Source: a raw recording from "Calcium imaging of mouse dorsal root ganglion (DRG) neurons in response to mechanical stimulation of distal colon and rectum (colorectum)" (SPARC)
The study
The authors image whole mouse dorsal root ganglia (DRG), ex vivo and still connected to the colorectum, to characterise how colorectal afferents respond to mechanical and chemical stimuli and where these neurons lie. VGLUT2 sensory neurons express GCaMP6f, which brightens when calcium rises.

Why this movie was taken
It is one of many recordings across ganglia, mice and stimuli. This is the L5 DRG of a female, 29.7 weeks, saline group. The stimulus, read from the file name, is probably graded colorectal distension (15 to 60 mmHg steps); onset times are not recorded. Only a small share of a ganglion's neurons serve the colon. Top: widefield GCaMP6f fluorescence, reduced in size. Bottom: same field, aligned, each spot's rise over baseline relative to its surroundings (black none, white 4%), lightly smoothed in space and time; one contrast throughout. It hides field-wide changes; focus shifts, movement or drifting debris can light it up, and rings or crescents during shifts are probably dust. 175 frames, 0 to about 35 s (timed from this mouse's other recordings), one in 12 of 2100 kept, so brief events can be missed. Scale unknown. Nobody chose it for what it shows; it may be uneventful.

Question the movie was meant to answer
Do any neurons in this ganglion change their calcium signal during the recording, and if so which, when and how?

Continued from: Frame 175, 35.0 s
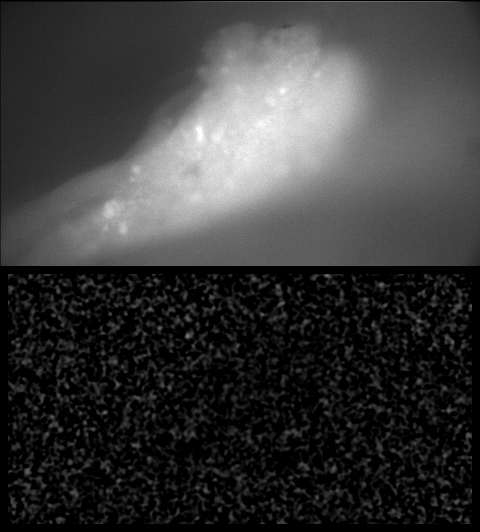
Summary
VGLUT2 sensory neurons in this L5 ganglion send axons to the periphery and spinal cord. When spikes invade a soma, voltage-gated channels admit calcium and GCaMP6f brightens, then dims as calcium is buffered and pumped out. The ganglion was pulled out of place four times, at about 5.2-9.9, 11.1-16.3, 17.9-22.9 and 24.3-29.3 s, each time farther. Graded distension has been given in this preparation as four 5-s steps (PMC6513768), so these holds probably mark the pressure steps; two other recordings of this ganglion shift on nearly the same schedule. The arcs that came and went fit fixed dust over moving tissue. One neuron in the lobed part fired: its signal appeared at 19.5 s, peaked at 19.9 s at about 2%, fell to half by 21.4 s and rose again weakly until 22.9 s. A slightly larger, briefer transient began near 33.8 s, peaked at 34.2-34.4 s and had nearly gone by 35.0 s. The bright somata never rose detectably, and no group of neurons was recruited.

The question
Yes: one neuron in the lobed part very probably changed its calcium signal twice, rising within about 0.4-0.6 s. It fell slowly the first time and within about 0.6 s the second. Weaker rises at the same site, at 13.7, 27.0 and 32.8 s, may be one or two spikes. The same site fires more strongly and for longer in another recording of this ganglion (9.5-18 s), which makes a particle or movement unlikely. A compact point near the rounded end rose slowly by about 1%, was highest from about 16 to 29 s and then declined; it persisted whether or not the tissue was displaced, so low-rate firing or focus drift could explain it. If the displacements mark pressure, the lobed cell's first burst began about 1.6 s into the third step, yet it was not clearly active in the fourth and fired again about 5 s after it. A distension response is therefore not shown. Deep somata, single spikes and field-wide changes could be missed.

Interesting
1. The responder does not stand out at rest, whereas the brightest somata stayed silent. Resting brightness may reflect expression, autofluorescence or calcium-loaded, unhealthy cells more than excitability. Confidence is moderate for the contrast and low for its cause. Depolarising all cells with high potassium, then staining for viability, would separate these.

2. The lobed cell does not follow the probable pressure steps, here or in the other recording, where it fires across a release and the next step. Earlier work found only seven of 791 colorectal afferents in L5, all high-threshold (PMC6513768), and such a cell should have fired in the strongest step. Spontaneous discharge or another target is likelier; a sensitised or after-discharging afferent is possible. Confidence in irregular firing is moderate. Full-rate data with the pressure record, repeated distensions, colorectal retrograde tracing and blocking the nerve would test this.

3. The ganglion itself appears to report the stimulus, moving in four growing steps with almost no neural response. Confidence in the movement is high, and in distension as its cause moderate to high. Recording pressure, or anchoring the nerve, would test it. In the other recording two mid-ganglion somata, silent here, fired during the second and third steps, so the focal plane or trial may decide which afferents are seen.

